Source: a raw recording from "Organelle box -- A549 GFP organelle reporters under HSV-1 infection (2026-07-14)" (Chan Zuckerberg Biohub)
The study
Live A549 human lung adenocarcinoma cells, each well carrying one of six GFP-tagged organelle markers, are left uninfected or infected with mCherry-tagged herpes simplex virus 1 (HSV-1) at MOI 3 and imaged on a spinning-disk confocal every 3 hours.

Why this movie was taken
It is one of 32 infected fields (wells C6, D6) filmed with the ATP1B3 marker; 17 uninfected fields (wells A6, B6) are the control. It was not chosen for what it shows and may be uneventful. Four panels show one field. Top left: GFP-ATP1B3, a plasma membrane marker, as a maximum projection that may not span the cells' whole depth. Top right: label-free phase. Bottom left: the virus's mCherry, which fills infected cells. Bottom right: Hoechst (DNA). The last three are single planes. There are 6 frames, at 0, 3, 6, 9, 12 and 15 h after virus was added; 0.351 µm per pixel. Cells can move, divide or detach unseen between frames. Fluorescence is reduced in size and shown at fixed contrast with gamma 0.7; the brightest parts can saturate. Bleaching, drift and focus are uncorrected. Fields of one well may overlap and are not independent replicates.

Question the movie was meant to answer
Do the plasma membrane marker, cell shape, nuclei and viral mCherry signal change over 15 h after HSV-1 is added, and if so when and in which cells?

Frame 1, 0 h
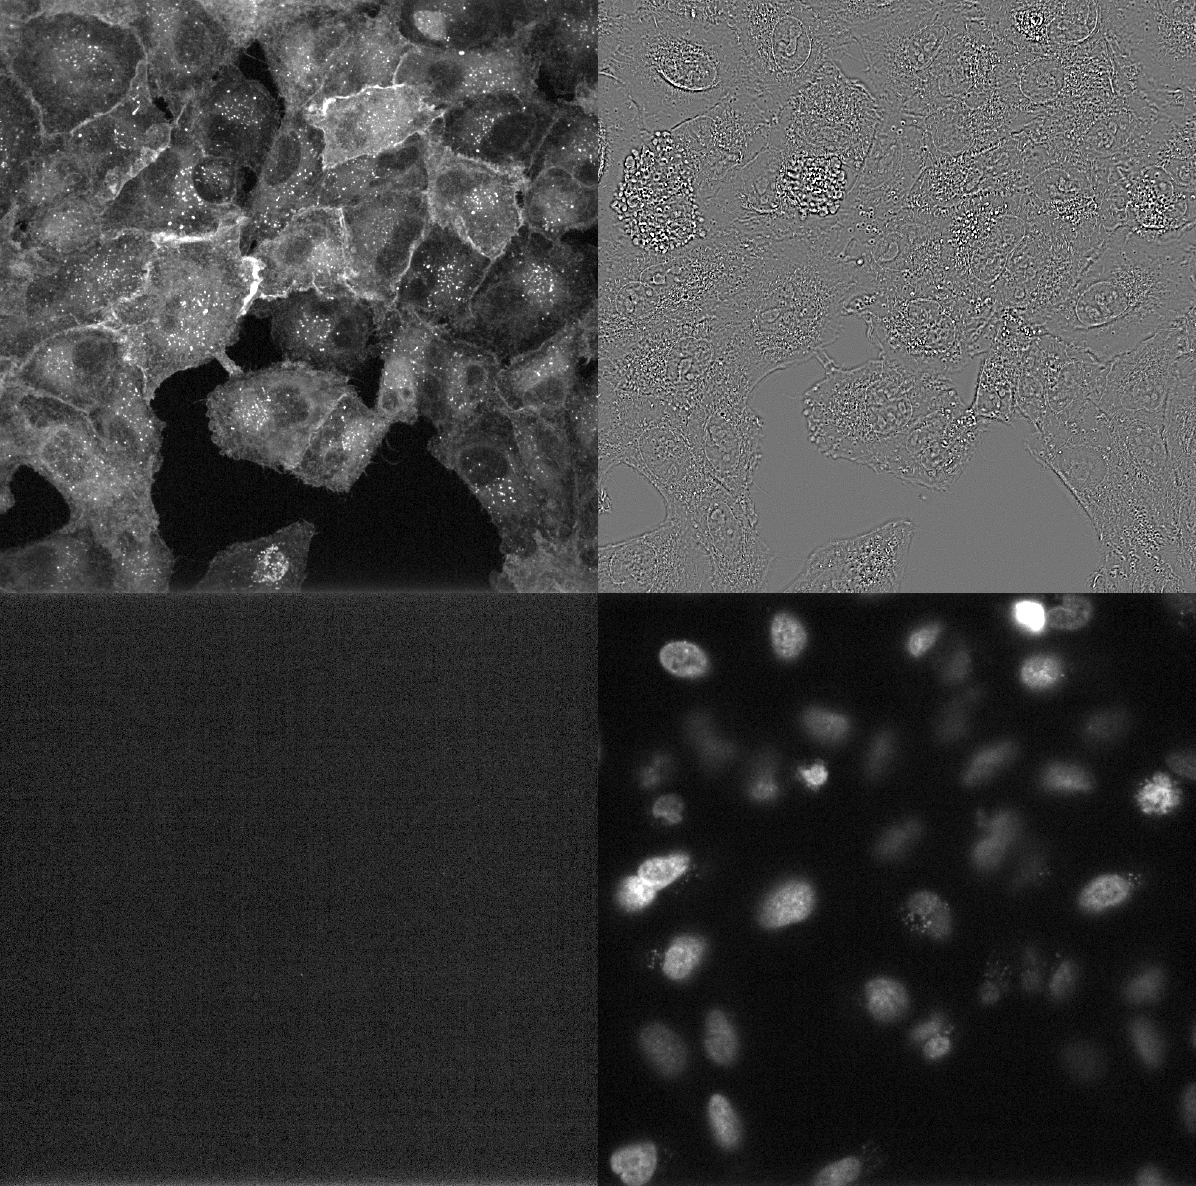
These A549 cells, from a lung adenocarcinoma, form a nearly continuous epithelial sheet with a few cell-free gaps. ATP1B3 is the β3 subunit of the Na⁺/K⁺-ATPase. In general the β subunit helps the catalytic α subunit fold, leave the ER and reach the plasma membrane, where the pump maintains the ion gradients that set cell volume and membrane potential. HSV-1 is known to fuse with the host cell, send its capsid to a nuclear pore and replicate its DNA in the nucleus, while its glycoproteins use the same secretory and endocytic routes as ATP1B3. The experiment asks whether infection disturbs that membrane and the cell's architecture.

At 0 h the cells look uninfected: no mCherry rises above background, as expected before viral genes have been expressed. GFP-ATP1B3 outlines cell contacts and ruffled free edges, brightest at a few junctions where membranes probably overlap or fold. It also marks clustered puncta, often beside the nucleus, probably endosomes or lysosomes carrying pump in transit. Expression varies between cells. Most cells are flat and spread, with smooth oval nuclei; dim ones may lie outside the Hoechst plane. A few cells are already densely granular, and some nuclei are compact and bright, so this stress, death or possible division predates any viral effect.

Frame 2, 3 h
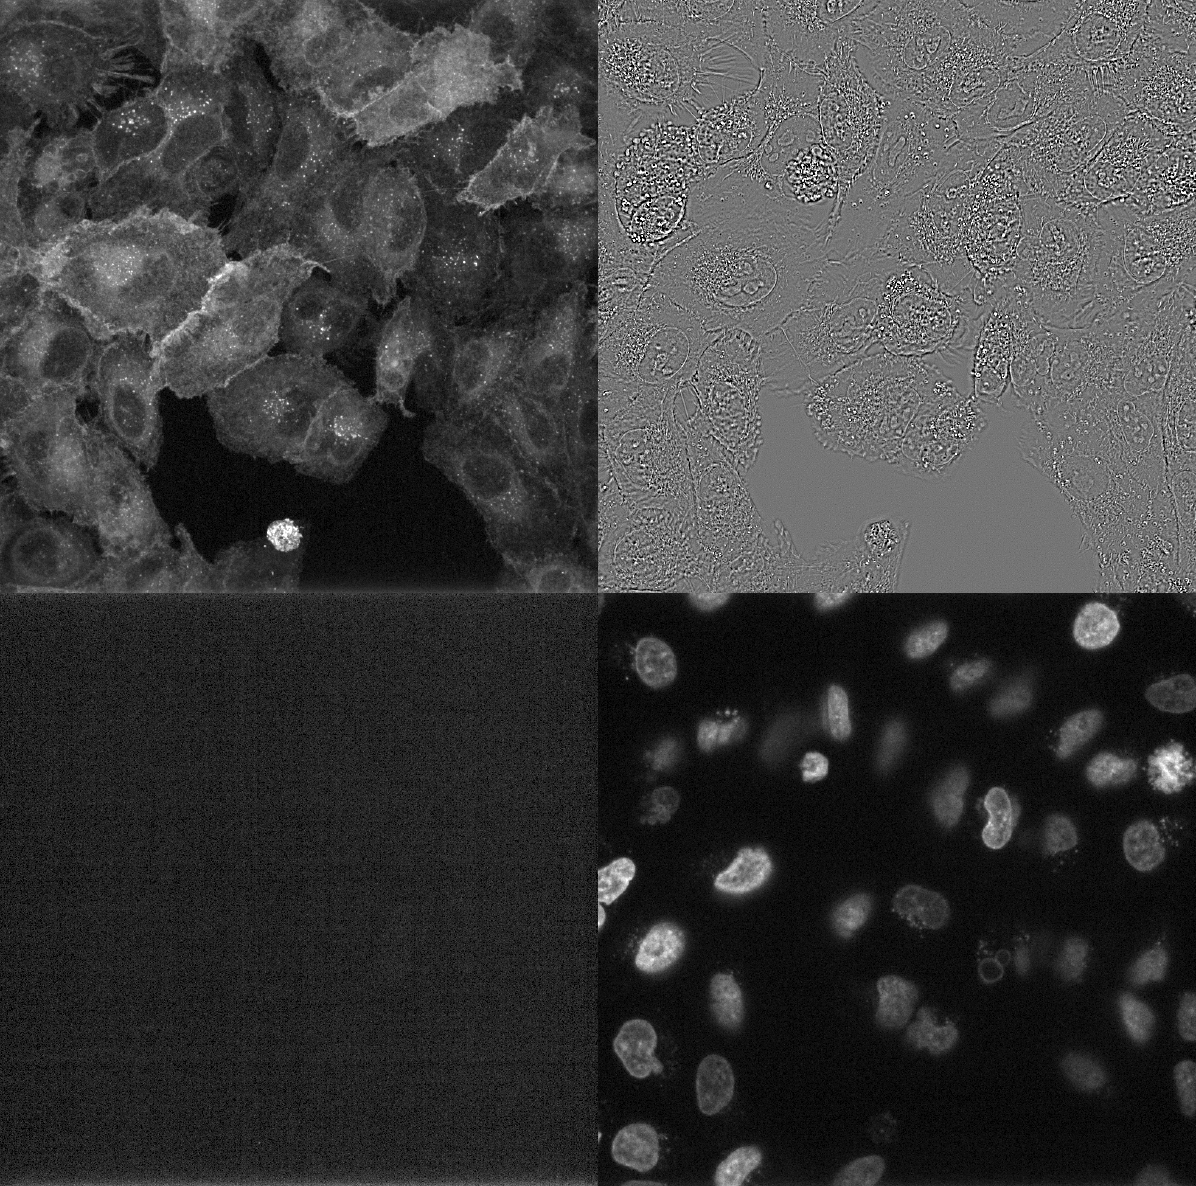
The sheet is still remodelling as motile epithelium, but viral gene expression is just emerging in one place: a narrow cell at the edge of the larger gap carries mCherry barely above background. The rest stay at background, which cannot separate uninfected cells from early infection, because the reporter must be transcribed, translated and matured before it shows.

Cells have shifted and spread, filling a small gap, as uninfected sheets also do. The brightest junctional folds of ATP1B3 are gone, and several cells carry the marker over broad, ruffled edges, probably as actin-driven protrusions overlap neighbours. One cell shows fine retraction-like fibres. ATP1B3 over the cells has dimmed by about a quarter, as in two other infected fields, whereas two uninfected fields barely change, so bleaching is a poor explanation. Reduced synthesis is possible: in infected fibroblasts the virion-borne vhs nuclease was already destroying cellular mRNA at 2 h [PMC7925104]. Puncta also lose contrast in uninfected fields, so that change may be focal.

A compact ATP1B3-rich, DNA-poor body sits on a spread cell with a smooth nucleus at the gap edge. A looser cluster lay in nearly the same place at 0 h, so it may be condensed vesicles or a dying fragment. Densely granular cells persist. Several nuclei appear indented, which is not attributable to virus without mCherry.

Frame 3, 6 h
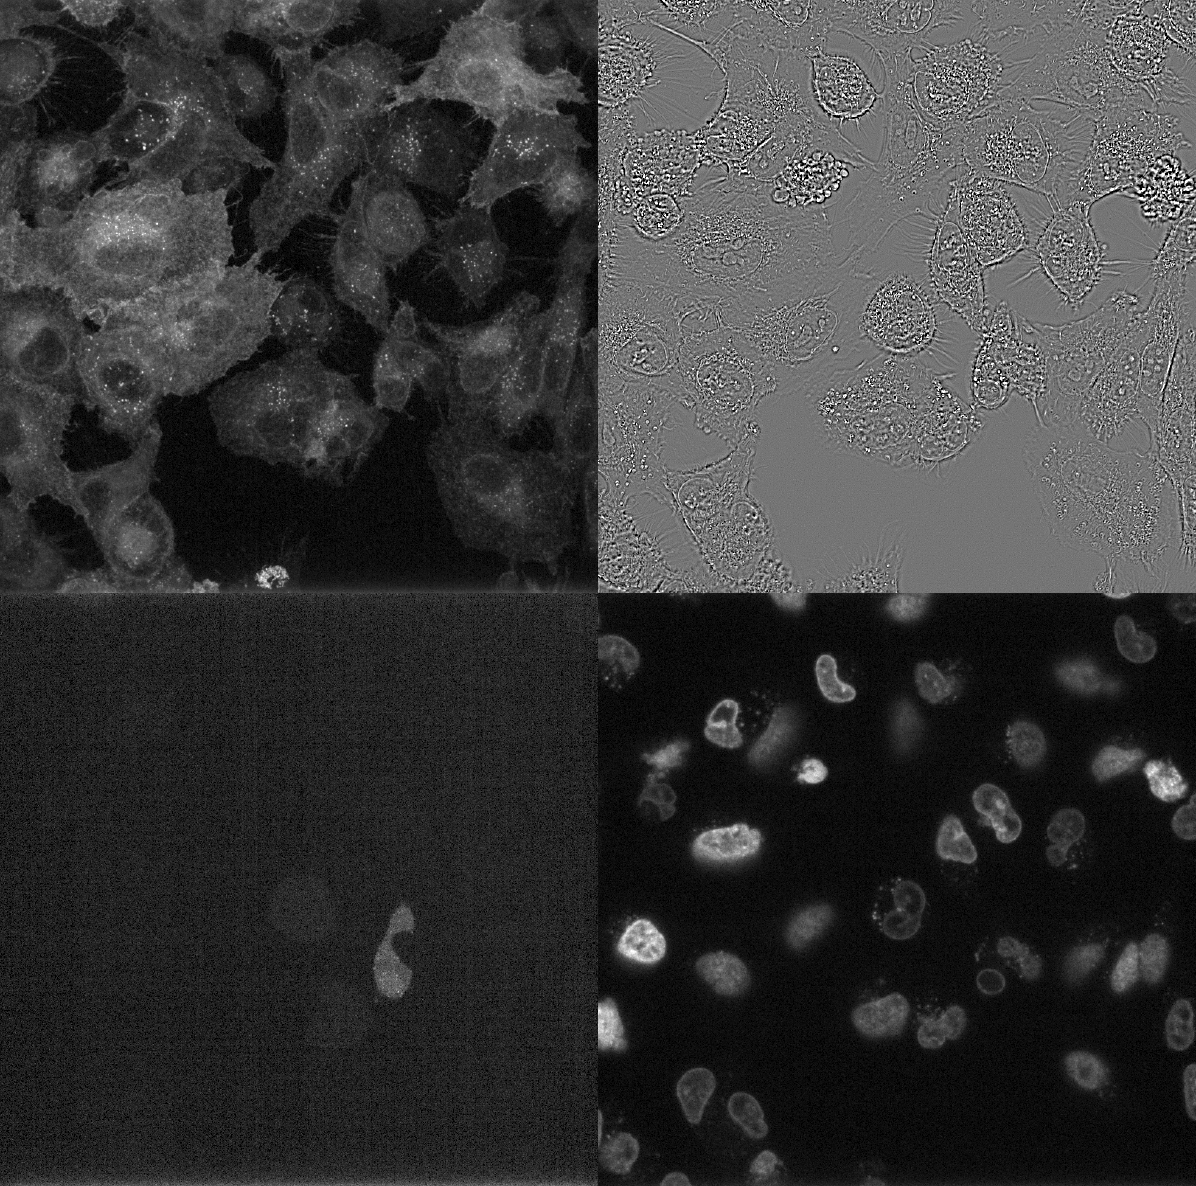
Viral gene expression has now become strong in one cell: the narrow cell at the edge of the large gap fills with mCherry, and at least two neighbours show faint signal. Their staggered onset probably reflects differences in viral dose or in how quickly each cell begins expression; at MOI 5, onset varied by more than 3 h between cells in other work [PMC5671993].

The sheet's earlier spreading has reversed. Many cells have pulled inward, opening clear spaces and leaving thin retraction fibres, with ATP1B3 still on their edges; several have rounded up. Weakened adhesion or increased contractility could do this. mCherry-negative cells retract too, yet uninfected sheets keep closing their gaps over the same hours, so infection still below detection, or something else particular to the infected wells, is more likely than ordinary culture stress. ATP1B3 over the cells is now about half its 0 h level, against a loss of about a sixth in uninfected fields.

More nuclei are lobed or folded with bright DNA rims, about a third of those measured and most in mCherry-negative cells, more than in uninfected fields. HSV-1 replication compartments can push chromatin to the nuclear edge, so this may precede visible mCherry, though sharper focus adds to it. Two mCherry-negative cells with dense DNA bleb strongly, suggesting apoptosis-like death. ATP1B3 puncta are again conspicuous near several nuclei.

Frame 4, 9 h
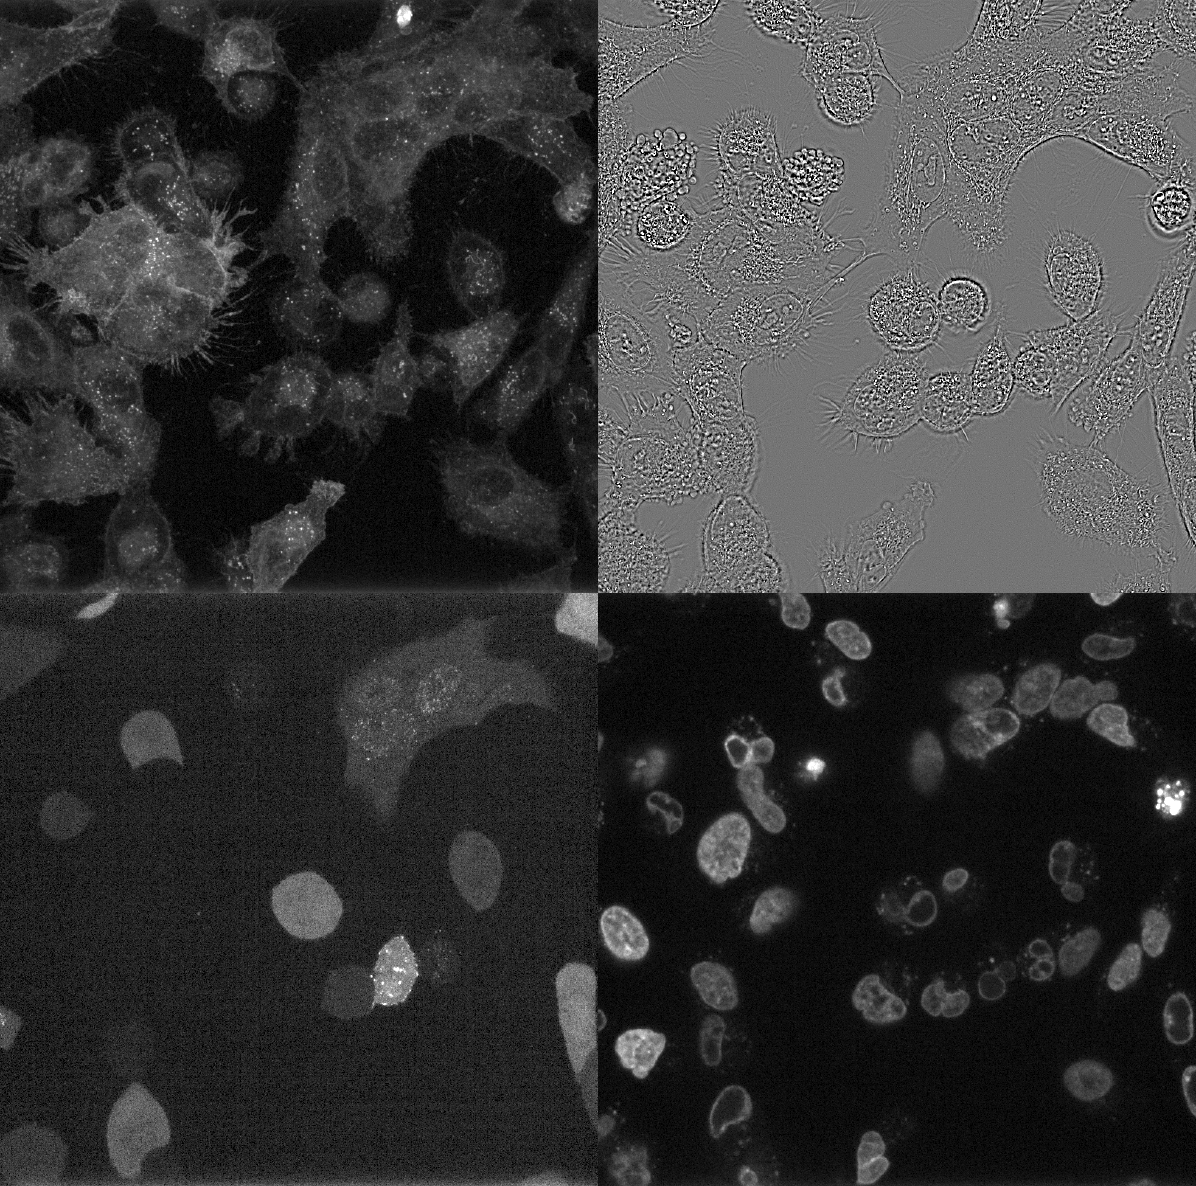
Viral gene expression has spread asynchronously through the field: more than a dozen cells or cell groups now carry mCherry. A faint cell from 6 h has brightened strongly, and the first positive cell now contains bright mCherry puncta, perhaps aggregates or vesicles.

Several cells next to a newly opened gap have probably fused into a syncytium. Weak mCherry extends evenly across a broad, spread body containing about four clustered nuclei, where nuclei were well separated and mCherry-negative at 6 h. An ATP1B3-rich cell that stood there among dim neighbours no longer stands out, as membrane mixing would predict. Faint ATP1B3 lines still run between some nuclei, so closely packed cells expressing alike remain possible. In general, HSV-1 glycoproteins at the cell surface can drive such fusion, and mutations in gB or gK make it extensive [PMC8472851].

Most mCherry-positive cells have dark-centred nuclei with DNA at the rim, whereas many negative nuclei stay textured, as nearly all do in uninfected fields. Viral replication compartments displacing chromatin [PMC6832731] are the likely cause.

Retraction continues in both classes: mCherry-negative cells rich in ATP1B3 bear long fibres, and the marker remains at their edges. One mCherry-negative blebbing cell now has DNA in fragments, supporting apoptosis without detectable viral expression.

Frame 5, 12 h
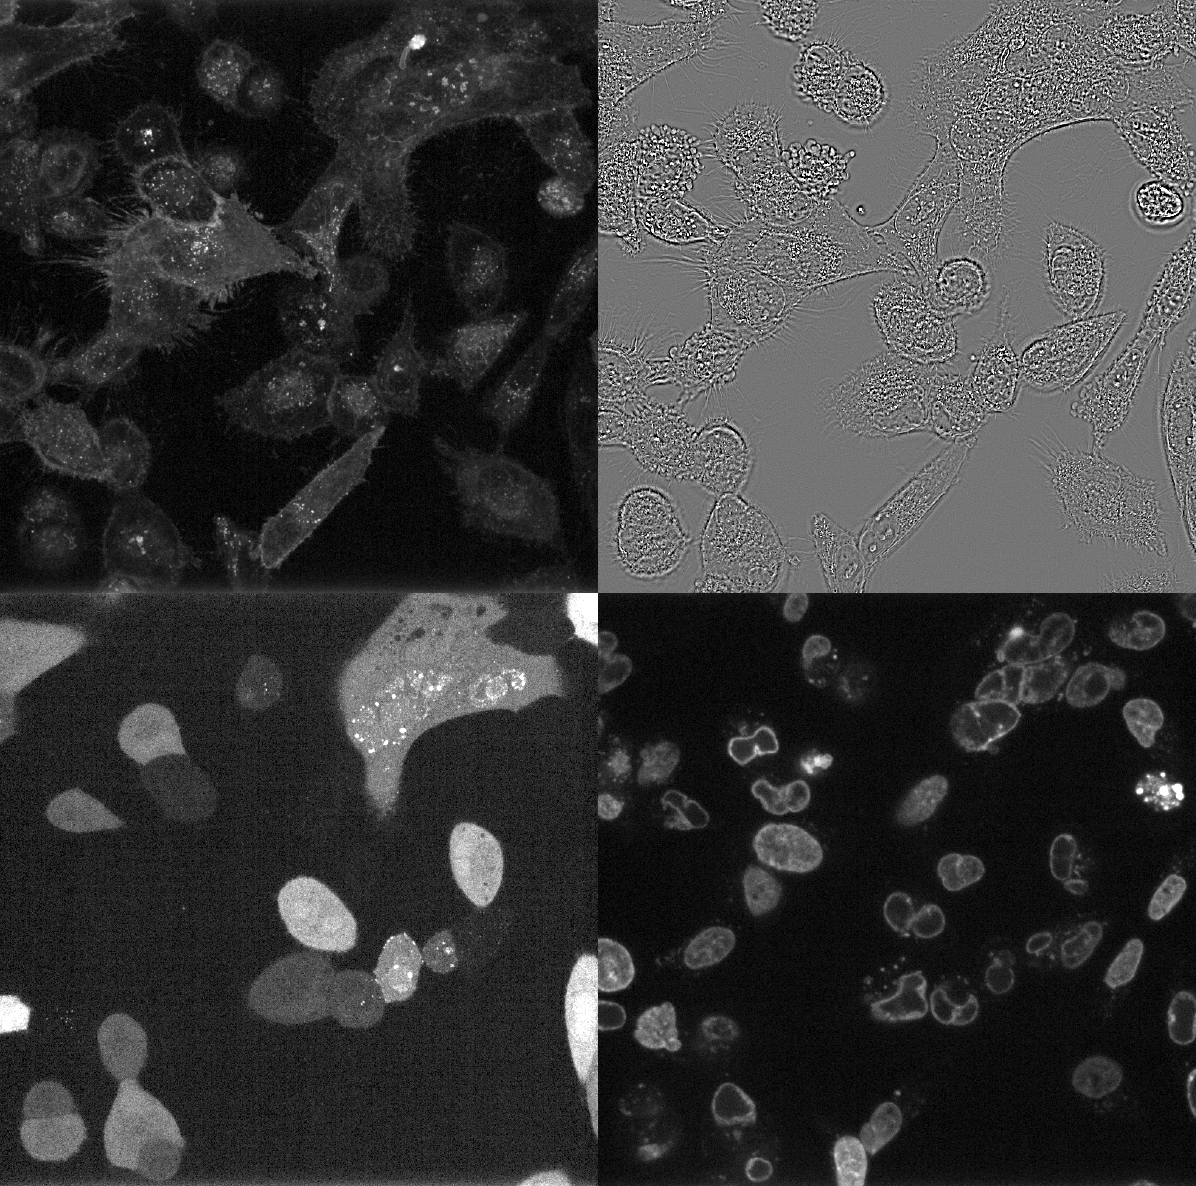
Viral gene expression is now strong and widespread, and nuclear remodelling tracks it within individual cells. The large spread cell beside the first mCherry-positive group has just become positive, and its folded, textured nucleus is now a dark interior with a thin DNA rim. A newly positive cell touching a brighter one shows a similar change. Replication compartments are the likely cause, though Hoechst alone cannot identify them.

The presumed syncytium has brightened three- to fourfold as one body, still without internal mCherry borders, and now holds about five or six nuclei, many of them hollowing together, which strengthens the fusion reading. It contains perinuclear mCherry clumps, dark vacuole-like spaces and enlarged ATP1B3 bodies, suggesting disturbed endosomal or secretory traffic. The brightest, tailed body also carries DNA, so it is probably cell debris. Compact ATP1B3 clusters also mark several other positive cells, while the marker remains faintly at cell edges. Over the cells its signal is down to about a quarter or a third of the 0 h level, in mCherry-negative cells as well, whereas uninfected fields have lost only about a fifth, so bleaching cannot explain most of the loss.

Many positive cells are rounded or oval with smooth edges. The mCherry-negative, ATP1B3-rich cells instead narrow and elongate, keeping textured nuclei, so retraction is not confined to cells with detectable expression.

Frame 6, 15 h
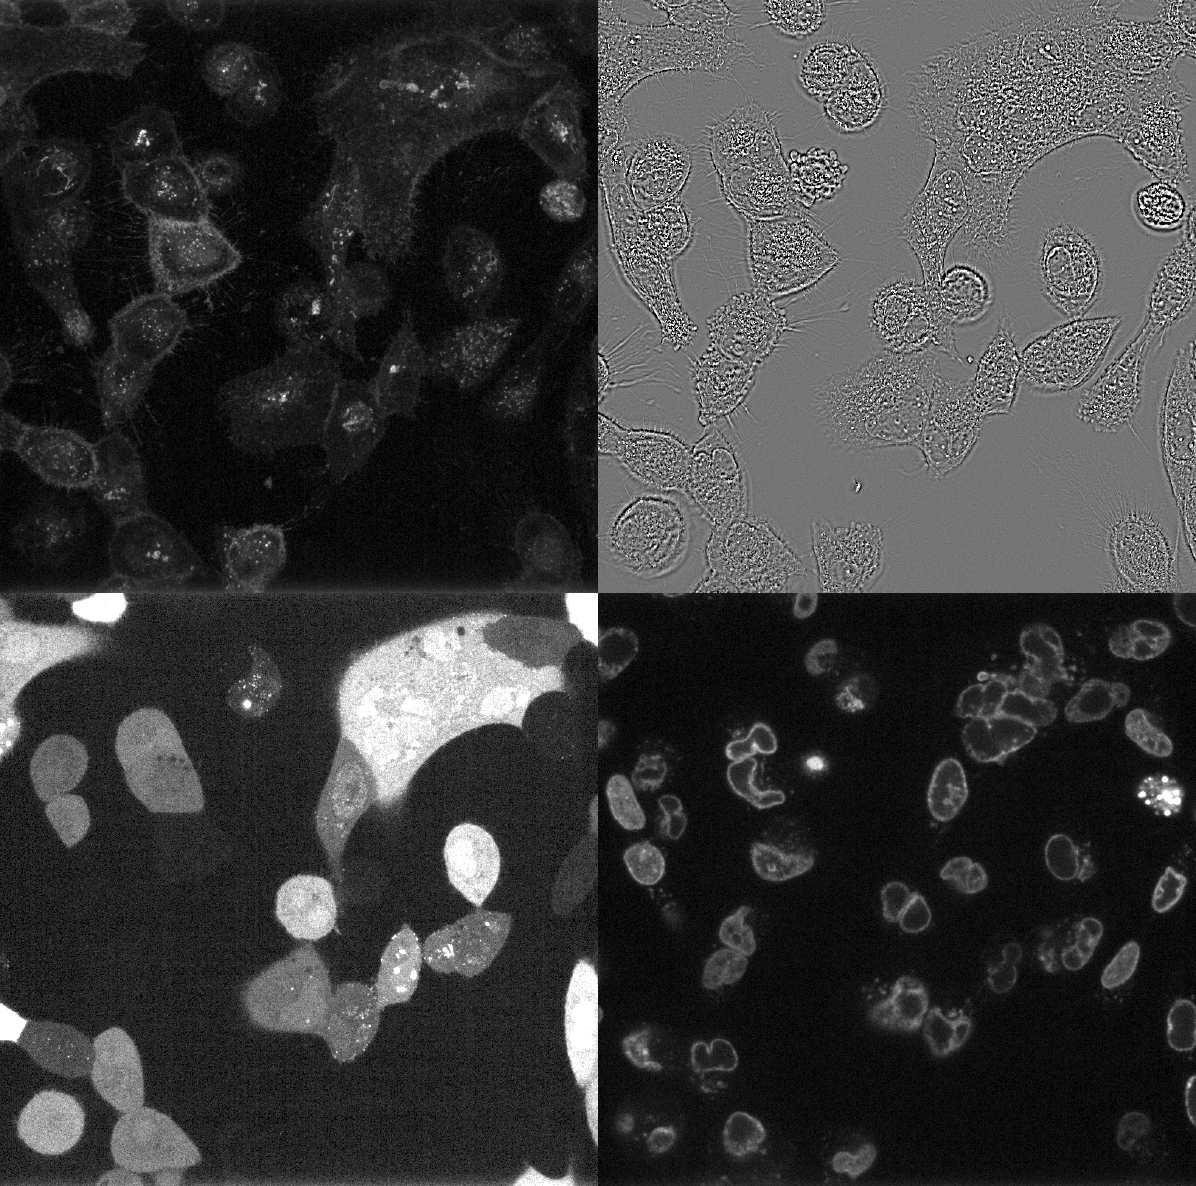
Viral gene expression keeps rising and is now reaching the ATP1B3-rich cells that retracted while still mCherry-negative. The broad fibre-edged cell has contracted into a compact triangle and is faintly positive. The narrow cell below the syncytium has also switched on, and its textured nucleus now has a darker interior and a sharper rim. A granular, blebbing cell has turned positive too, its blebs gone and its nucleus ring-like, so blebbing did not always mean death. Some earlier retraction may therefore have been infection below detection, although a few contracted cells remain negative.

The syncytium has brightened greatly, with mCherry strongest over its clustered nuclei. Two weaker neighbours, one newly positive and one brightening from faint signal, meet it at sharp intensity borders, so they probably have not fused and the shared interior is better explained by fusion. Elsewhere, a bright cell and its dimmer partner have drawn closer in mCherry but keep a sharp step at their border, so delayed expression suffices. A rounded body that had two mCherry levels is now uniform, and mCherry puncta fill a weakly positive cell beside a small bright one; fusion or delayed expression could explain either.

ATP1B3 persists on some edges, but in many positive cells it is mainly compact internal clusters, consistent with altered trafficking. Its level over the cells is about a fifth of that at 0 h, against a loss of a fifth to a quarter in uninfected fields. The two remaining mCherry-negative blebbing cells keep condensed or fragmented DNA.

